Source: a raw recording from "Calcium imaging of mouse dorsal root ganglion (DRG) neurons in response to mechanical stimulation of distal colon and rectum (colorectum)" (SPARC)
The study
The authors record whole DRGs still connected to the colorectum ex vivo, to characterise how colorectal sensory neurons respond to mechanical and chemical stimuli and where they lie in thoracolumbar and lumbosacral ganglia.

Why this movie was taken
It is one of many routine recordings, not chosen for what it shows. T12 ganglion, female mouse, 16 weeks, zymosan group; VGLUT2 sensory neurons express GCaMP6f (brighter when calcium rises). Stimulus, read from the file name: fluid flow along the colorectal lining (mucosal shear); onset times not recorded. Only a small share of a ganglion's neurons serve the colon. Widefield. Top: fluorescence as deposited, reduced in size. Bottom: same field, aligned, each spot's rise over its baseline relative to its surroundings (black none, white 4%), lightly smoothed in space and time; whole-field changes are hidden, and movement, focus shifts or drifting debris can light it up. Rings or crescents when tissue shifts are probably dust on the optics. 175 frames, 0 to 34.8 s, one in 12 of 2100 kept, so brief events can be missed. The record's frame rate and pixel size do not fit this file; scale unknown.

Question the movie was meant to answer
Do any neurons in this ganglion change calcium during mucosal shear, and if so which, when and where?

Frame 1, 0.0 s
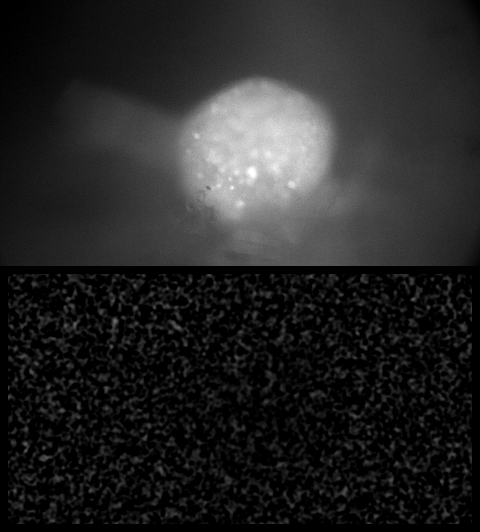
The T12 ganglion houses the cell bodies of sensory neurons, some of which probably reach the colorectum through the splanchnic nerves. Each neuron has one axon that splits, with one branch to the periphery and one to the spinal cord. When flow shears the mucosa, mechanosensitive endings there can depolarise and fire. Spikes travelling centrally also invade the soma, where voltage-gated channels admit calcium and GCaMP6f brightens. The soma thus reports what a distant ending felt, and since few neurons here serve the colon, even a real response may involve only one or a few cells. Zymosan, an inflammatory agent, sensitises colorectal afferents in other work, but this recording alone cannot test that.

For now the ganglion looks quiet. It glows as a rounded mass with a dim nerve or root leaving one side, its haze coming from many out-of-focus VGLUT2 neurons. A scatter of brighter somata stands out, mostly in the half away from the dome-shaped edge. Their brightness does not mean they are firing: they may express more sensor, lie nearer the focal plane, or hold higher resting calcium, as stressed cells can. The change map shows only fine noise inside and outside the ganglion, with no soma-sized rise, so no neuron is detectably above baseline.

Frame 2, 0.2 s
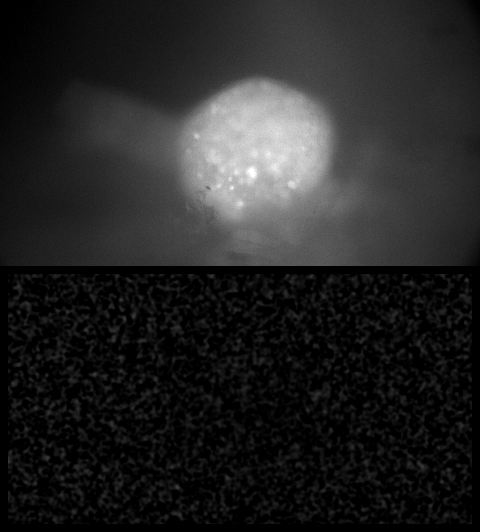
The ganglion's neurons stay at rest over this fifth of a second: the same bright somata keep their brightness, and none rises above its baseline by more than the noise. The fine speckle is rearranged and slightly fainter both inside and outside the ganglion, so it comes from the measurement and not from calcium in the cells.

The steady glow of the bright somata fits stable sensor content or resting calcium. It cannot yet rule out recent firing, because in DRG somata calcium usually clears over hundreds of milliseconds to seconds, longer than this interval. Either flow has not yet started, or it has not driven enough spikes into any visible soma. A single spike may admit too little calcium to show through the haze of out-of-focus neighbours, so this silence does not mean that the colorectal endings are silent.

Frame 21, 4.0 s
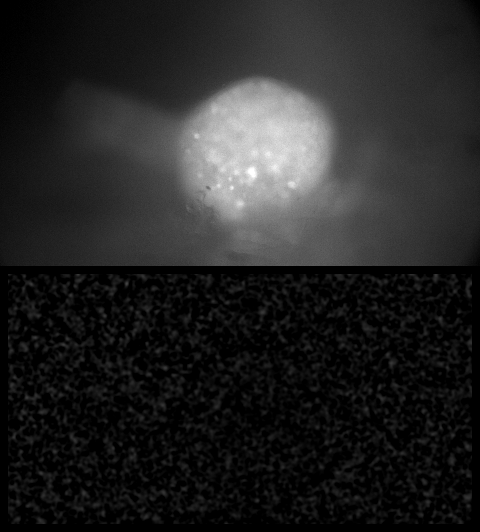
The ganglion stays quiet for almost four more seconds. The bright somata keep their places and relative brightness, and the change map shows only shifting speckle, no stronger over the ganglion than over the empty bath, with no soma-sized spot that persists.

The longer wait tells us more about the bright cells. Had they just fired a burst, pumps and exchangers would probably have cleared much of the calcium by now and their glow would have sagged. Its steadiness favours high sensor content, a position near the focal plane or stably raised resting calcium, although tonic firing at a constant rate could also hold a plateau.

There is also no sign of intermittent spontaneous bursting, which inflamed sensory neurons can show in other work. Flow may not have begun, or it may not yet recruit a visible T12 neuron strongly enough; without an onset time, these cannot be told apart.

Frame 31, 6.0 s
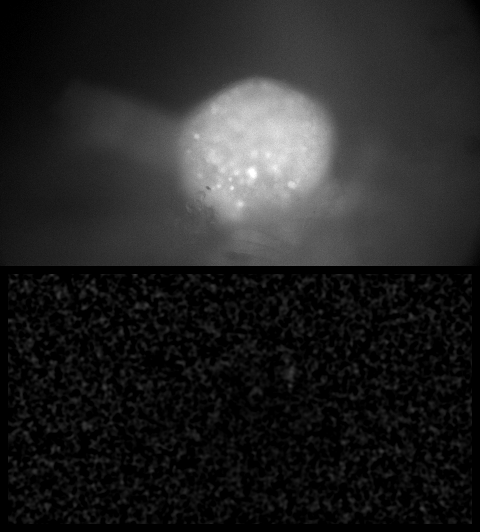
A neuron in the dome-side half of the ganglion, on the side away from the nerve, may be starting to take in calcium. A faint, slightly elongated patch, roughly the size of a soma, emerges there at about 4.6–5.0 s, dips near 5.4 s and stands above the speckle again at 6.0 s, about 0.5% over its surroundings. No discrete bright soma marks the site, and the conspicuous bright somata keep their relative brightness.

If a neuron lies there, it is probably deep or weakly labelled, and two small pulses of calcium entry close together would give this stepwise climb. In other colorectal ganglia a soma's GCaMP6f signal takes 1–2 s to return to baseline after a spike, so spikes closer than that sum (PMC6513768).

The ganglion does shift slightly at about 5.8 s, by a few hundredths of a soma's width. The patch appeared a second earlier, so that shift did not start it. It is still too faint to call firing with confidence, and nothing ties it to shear.

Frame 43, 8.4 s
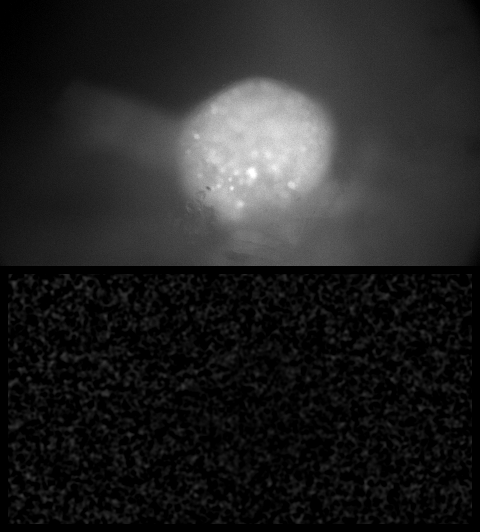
The dome-side candidate away from the nerve reaches its peak and then clears its calcium. The patch stands about 0.6% above its surroundings from 6.0 to 7.4 s, weakens from about 7.6 s and is back in the speckle by about 8.4 s. A rise building over roughly two seconds, a hold of a little over one and a fade of about one second suit a short run of spikes in a deep or weakly labelled neuron, followed by removal of calcium by pumps and exchangers.

Movement explains it less well. The ganglion's small shift at about 5.8 s was a lasting step, whereas the patch came before it and faded afterwards. The same site also brightens for several seconds in a separate recording of this ganglion at the same depth, as expected of a neuron that stays in place. No soma outline ever forms, so it remains a candidate.

A broad faint area near 6.8 s lies far from it, at the dome edge toward the nerve, where brightness falls steeply and a shift of the tissue shows most. A brief streak near 6.4–6.6 s sits on the dark specks at the lower margin. Neither marks a recognisable cell. The other bright somata keep their relative glow.

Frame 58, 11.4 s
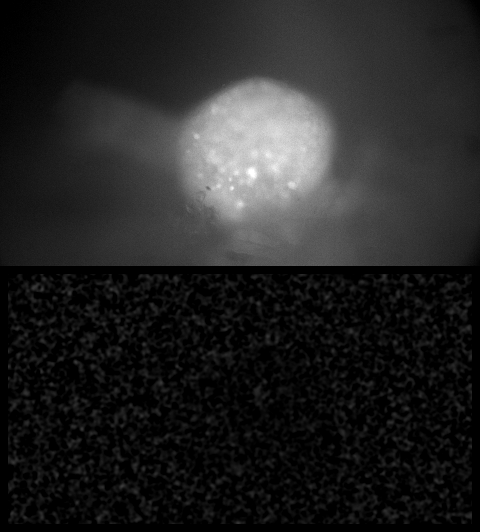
Most of the ganglion's neurons remain at rest for another three seconds. The bright somata keep their relative glow, and the flicker is no stronger over the ganglion than over the bath.

One weak exception lies near the middle of the ganglion. A soma-sized smudge stands slightly above the speckle from about 10.6 s and is still traceable at 11.4 s, some 0.4% over its surroundings. A spike or two in a neuron lying outside the focal plane could do this, but the spot is close to the detection limit and no clear soma marks it, so I rank it low.

The earlier dome-side candidate has not built up again. A neuron under steady drive with regular spiking would probably have summed into a visible plateau over this time, because GCaMP6f and calcium clearance are slow compared with the intervals between spikes in a brisk train. So either flow has not begun, or the colorectal neurons in view are insensitive to it or firing too sparsely to detect.

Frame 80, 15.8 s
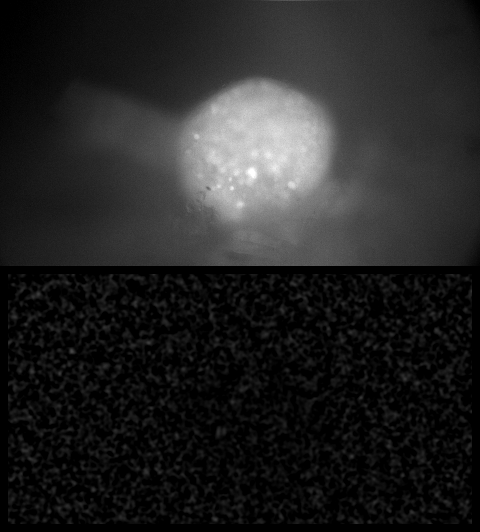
A recognisable neuron probably takes in a small pulse of calcium. One of the two moderately bright somata beside the brightest cell, the one farther from the nerve, gains about 0.8–1% over its surroundings, peaking at 15.0 s, and is back at baseline by about 15.6–15.8 s. The spot is as wide as a soma and centred on that cell.

A visible pulse of about a second fits one or a few spikes. In other colorectal ganglia a single spike raises GCaMP6f in the soma by a few per cent, and the signal is gone within 1–2 s (PMC6513768); here the haze of out-of-focus neighbours would dilute it. A shift of a bright cell against its surroundings would be the main alternative, but the ganglion holds still at this moment. With one small pulse, chance flicker is not fully excluded.

The faint smudge near the ganglion's middle fades by about 13 s, and the dome-side candidate stays silent. The other bright somata keep their relative glow, so any flow now running is not driving a group of visible neurons.

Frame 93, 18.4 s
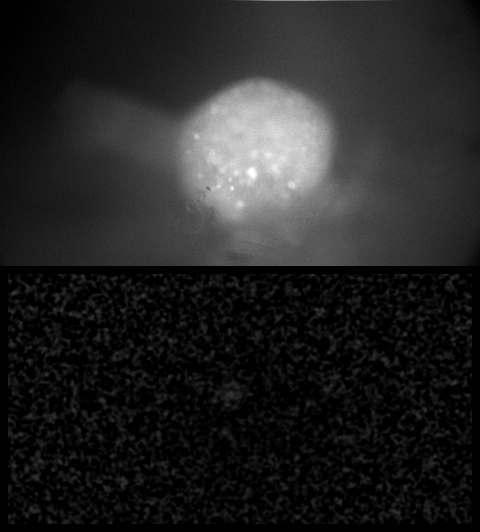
A neuron or small cluster lying deep in the ganglion is probably taking in calcium. A soft patch in the dome-side half, toward the nerve, begins at about 16.0 s, is clear by 17.0 s and holds through 18.4 s at about 0.5% above its surroundings without building further. That persistence sets it apart from the brief flickers, and fits a short burst whose calcium clears slowly, or low-rate firing in which entry balances removal.

The patch is about twice as wide as the sharp somata, with no discrete cell visible at that spot, as expected if light from an out-of-focus soma spreads through the tissue above it, or if neighbouring somata are active together. Movement is unlikely, since the ganglion holds its position and the bright somata, where a shift should show most, stay at noise level. A local focus change remains possible.

It lies several soma widths from the 5–8 s patch, on the opposite, nerve-facing side, so these are two different sites and not one neuron firing twice. With no flow onset known, shear is only one possible cause.

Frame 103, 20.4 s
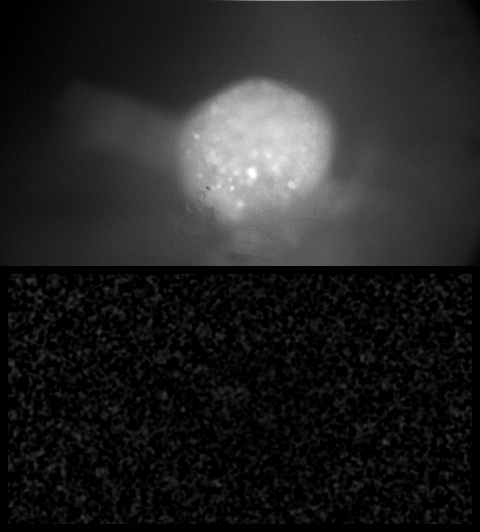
The deep candidate toward the nerve is past its peak but has not cleared its calcium. The patch holds near 0.5% until about 19.0 s, drops to roughly 0.3% by 19.2–20.0 s, and stays at that level at 20.4 s, ragged and only just above the speckle to the eye. A rise over about a second, a hold of two seconds and a partial decline suit a neuron or small cluster whose firing slowed. Pumps, exchangers and mitochondria would be removing calcium while a little still enters, or the removal is simply slow.

The time course strengthens the case for a cell without proving one: the patch never gained a soma outline, and a local focus change that slowly reversed could look similar. The bright somata stay at noise level, so no wider group of neurons joined in. If this is a response to shear, it is confined to one cell or a small cluster; spontaneous firing would look the same.

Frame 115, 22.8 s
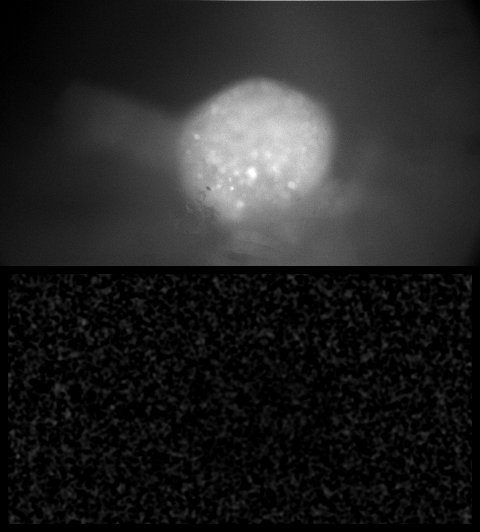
Two places in the ganglion hold raised calcium over this interval. The deep candidate toward the nerve has not returned to rest: its soft patch stays about 0.3% above its surroundings until about 22.6 s. In other colorectal ganglia a soma clears a spike's signal within 1–2 s (PMC6513768), so a tail of more than three seconds suggests continued low-rate firing or slow removal after a larger load. A slowly reversing focus change would also do this.

Meanwhile the moderately bright soma beside the brightest cell brightens again. It gains about 0.7% around 21.8–22.4 s and is fading by 22.8 s, at the same spot and nearly the same size as its pulse at 15.0 s. A second pulse of this size in the same recognisable soma, with the ganglion holding still, makes chance or movement less likely and a neuron firing now and then more likely.

The other bright somata keep their relative glow. Sparse, unsynchronised firing in one or two cells could be spontaneous or could be driven weakly by flow; without an onset time these cannot be told apart.

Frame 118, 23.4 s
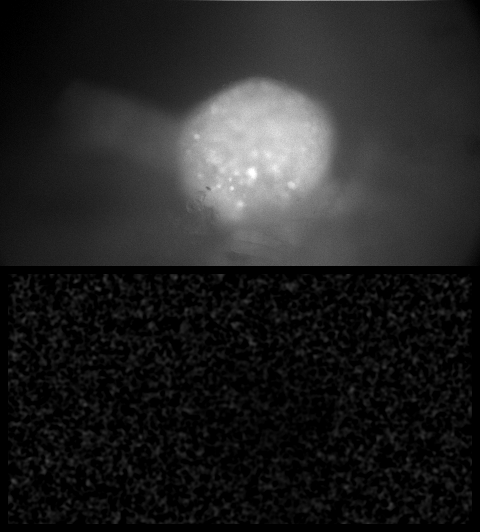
Both active sites are settling over this short interval. The moderately bright soma beside the brightest cell is back at its baseline, as expected about a second after a small pulse of calcium. The deep candidate toward the nerve is now down to a faint trace, nearly lost in the speckle, so its calcium is probably still being cleared. The other bright somata keep their relative glow, and no new soma-sized rise persists from one moment to the next.

The speckle is fainter over the ganglion than over the bath, probably because the bright tissue gives a steadier fractional signal. A modest calcium rise in a well-focused soma should therefore stand out, which makes the quiet of the other visible neurons more convincing. It says less about deep cells, whose signal is diluted by the glow of their neighbours.

Just over half a second is too short to show whether flow has started, stopped or failed to excite T12 afferents.

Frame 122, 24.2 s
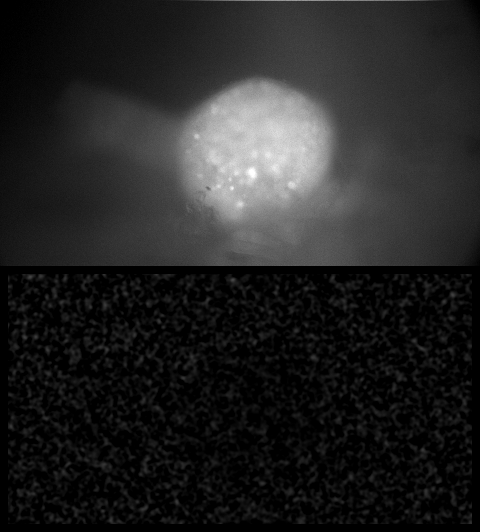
The ganglion is close to rest again. The deep candidate toward the nerve leaves only a last trace that is lost at about 24.2 s, so its episode lasted some eight seconds from first rise to final fade, with most of the calcium signal in the first three. The moderately bright soma that pulsed at 15.0 and 22.0 s stays quiet, and the other bright somata keep their relative glow.

A strong early phase and a long weak tail would suit an ending that fires at first and then adapts slowly, or a spontaneous burst that tails off. A rapidly adapting ending under steady flow would probably have produced a shorter signal, unless the soma clears calcium slowly. A passing focus change could still mimic all of this, and the timing of flow is unknown.

The strongest flicker lies mainly over the dim nerve and the bath beside it, where it forms no band along the nerve. It therefore gives no evidence of axonal calcium, although spikes in thin axons could easily pass unseen here.

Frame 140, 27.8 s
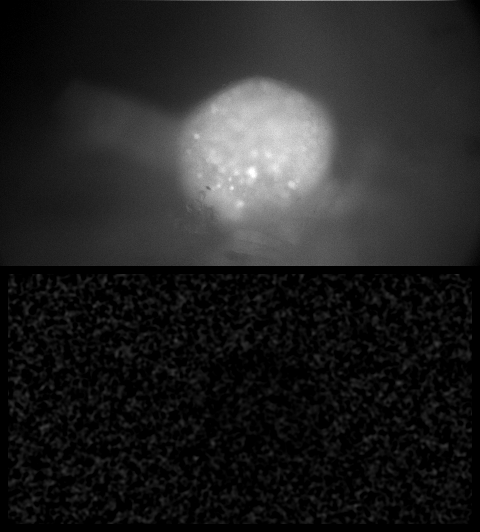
The ganglion's neurons are mostly at rest for another 3.6 s. The deep candidate toward the nerve has been at baseline since about 24.4 s and does not resume. That is long enough for a DRG soma to clear a short burst, so leftover calcium is unlikely to be hiding a new one.

The moderately bright soma beside the brightest cell may stir once more. It rises by about 0.5% at 26.6–27.2 s, at the same spot as its pulses at 15.0 and 22.0 s but weaker. On its own this would not rise clearly above chance; as a third small rise at a place that has already pulsed twice, it is better read as possible sparse firing than as flicker. Such isolated small pulses are what one or a few spikes at a time would leave.

The other bright somata keep their relative glow. The flicker remains weaker over the ganglion than over the bath and dim nerve, where the largest changes again form no lasting spot or band, so there is no sign of calcium in the axons. Any shear acting now is recruiting no wider group of visible neurons.

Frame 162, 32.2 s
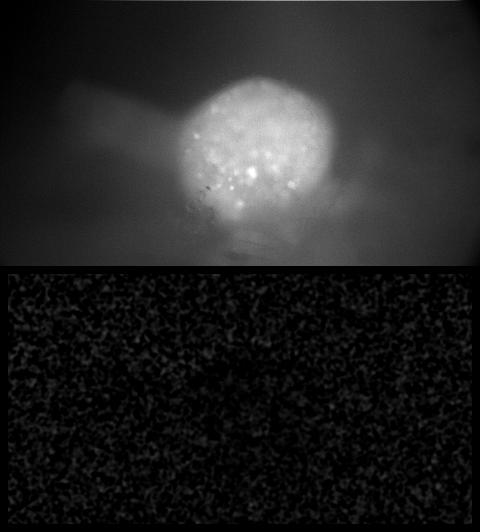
A small neuron at the dome-shaped edge of the ganglion probably takes in calcium, in the strongest transient so far. A compact, soma-sized spot just inside that edge begins to rise at about 30.2 s, stands about 1.5% above its surroundings from 30.6 to 31.4 s, and has faded by 32.2 s. A short burst followed by clearance takes about this long.

No discrete bright soma marks the site, so the cell may be weakly labelled at rest. Brightness falls steeply at the edge, but the ganglion's last small shift was over by about 28.0 s, and it holds still while the spot comes and goes. The same spot also brightens briefly in a separate recording of this ganglion at the same depth, as a neuron in place would. I therefore rank it above the deep candidate.

Just before, the moderately bright soma beside the brightest cell gives another small pulse of about 0.8%, at 29.6–30.0 s. It has now pulsed clearly three times, roughly 7–8 s apart. The two cells do not rise together, and the deep candidate stays silent, so this does not look like a coordinated response to shear, though scattered colorectal neurons need not fire together.

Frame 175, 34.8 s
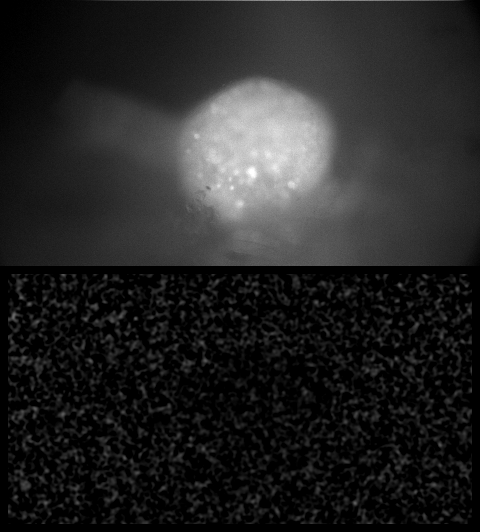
The dome-edge neuron probably takes in calcium a second time as the recording ends. The spot just inside the dome-shaped edge brightens again at 34.2–34.6 s, in the same place as at 30–32 s and at about half the strength. The ganglion holds still, so a second burst is likelier than movement. Its decay is cut off, and the general strengthening of speckle at 34.8 s over bath and ganglion alike is probably because smoothing has fewer frames to average at the end, not a late wave of calcium entry. Other specks near the edge, as at 32.6 s, lie elsewhere and do not last. The soma beside the brightest cell and the deep candidate stay quiet.

Across the recording, a few neurons at most show small transients, at different times: the dome-edge cell, the moderately bright soma with three clear pulses, and more doubtfully the deep patch and the earlier dome-side patch. This is sparse, unsynchronised firing. It could be spontaneous or weakly evoked by flow, and without an onset it cannot be assigned. It does not show that T12 afferents respond to shear, that the rest are insensitive to it, or whether zymosan altered them.

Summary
The T12 ganglion holds sensory somata whose peripheral axons run to distant targets, for a few of them probably the colorectum. When shear excites an ending, spikes can invade the soma, open voltage-gated calcium channels and brighten GCaMP6f; pumps, exchangers and mitochondria then clear the calcium.

Most visible neurons stayed at rest for the 34.8 s, and most bright somata kept their relative glow. Four sites rose by about 0.5–1.5% at different times while the tissue held nearly still. A faint patch in the dome-side half, away from the nerve, rose from about 4.6 s, peaked at 6–7.4 s and was gone by about 8.4 s. One moderately bright soma beside the brightest cell pulsed at about 15.0, 22.0 and 29.8 s, with a weaker rise near 27 s. A broad, soft patch toward the nerve rose from 16.0 s, held until 19.0 s and decayed slowly until about 24.2 s. A compact spot at the dome edge gave the strongest transient at 30.2–32.0 s, and a smaller one at 34.2–34.6 s.

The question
The movie answers this only partly. Yes, a few neurons probably change calcium, but no change can be tied to shear, because the flow onset is unknown. The best cases are the dome-edge spot (31.2 s) and the recognisable soma (15.0, 22.0 and 29.8 s); both are soma-sized and recur in place. The broad patch toward the nerve (17–19 s, clear at 18.4 s) is probably a deep neuron or small cluster, though a local focus change remains possible. The patch away from the nerve (6–7.4 s) is fainter. The dome-edge site and the patch away from the nerve also brighten in another recording of this ganglion at the same depth, probably made during distension. That supports fixed cells, and fits either spontaneous firing or neurons sensitive to both stimuli, a class described in lumbosacral ganglia (PMC6513768). The movie argues against widespread strong recruitment of well-focused neurons, but cannot exclude sparse spikes, deep responders or skipped brief events.

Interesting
1. One soma gave three clear small pulses about 7–8 s apart. One or a few spikes each time would explain their size and length, as spontaneous firing or as weak, intermittent drive from the gut. Confidence is moderate for real transients and low for any rhythm. All 2100 frames, recordings without flow, and a nerve block between colon and ganglion would separate these; in other work lidocaine on the nerve silenced spontaneous firing that came from inflamed tissue (PMC11017743).

2. The patch toward the nerve is about twice as wide as a soma and decayed over several seconds. It could be one blurred neuron or several active together; after colonic inflammation, satellite glia around different neurons become more strongly coupled by gap junctions (PMC4602093). Confidence is moderate for a real transient and very low for coupling. Confocal or two-photon imaging would test the first, and a gap-junction blocker the second.

3. A few somata, mostly away from the dome edge, glow steadily. High sensor content, better focus or raised resting calcium in stressed cells could explain this. The cause is unknown. A calcium-insensitive reference fluorophore, a viability dye and a high-potassium challenge would separate these, and show whether the bright cells can still respond.

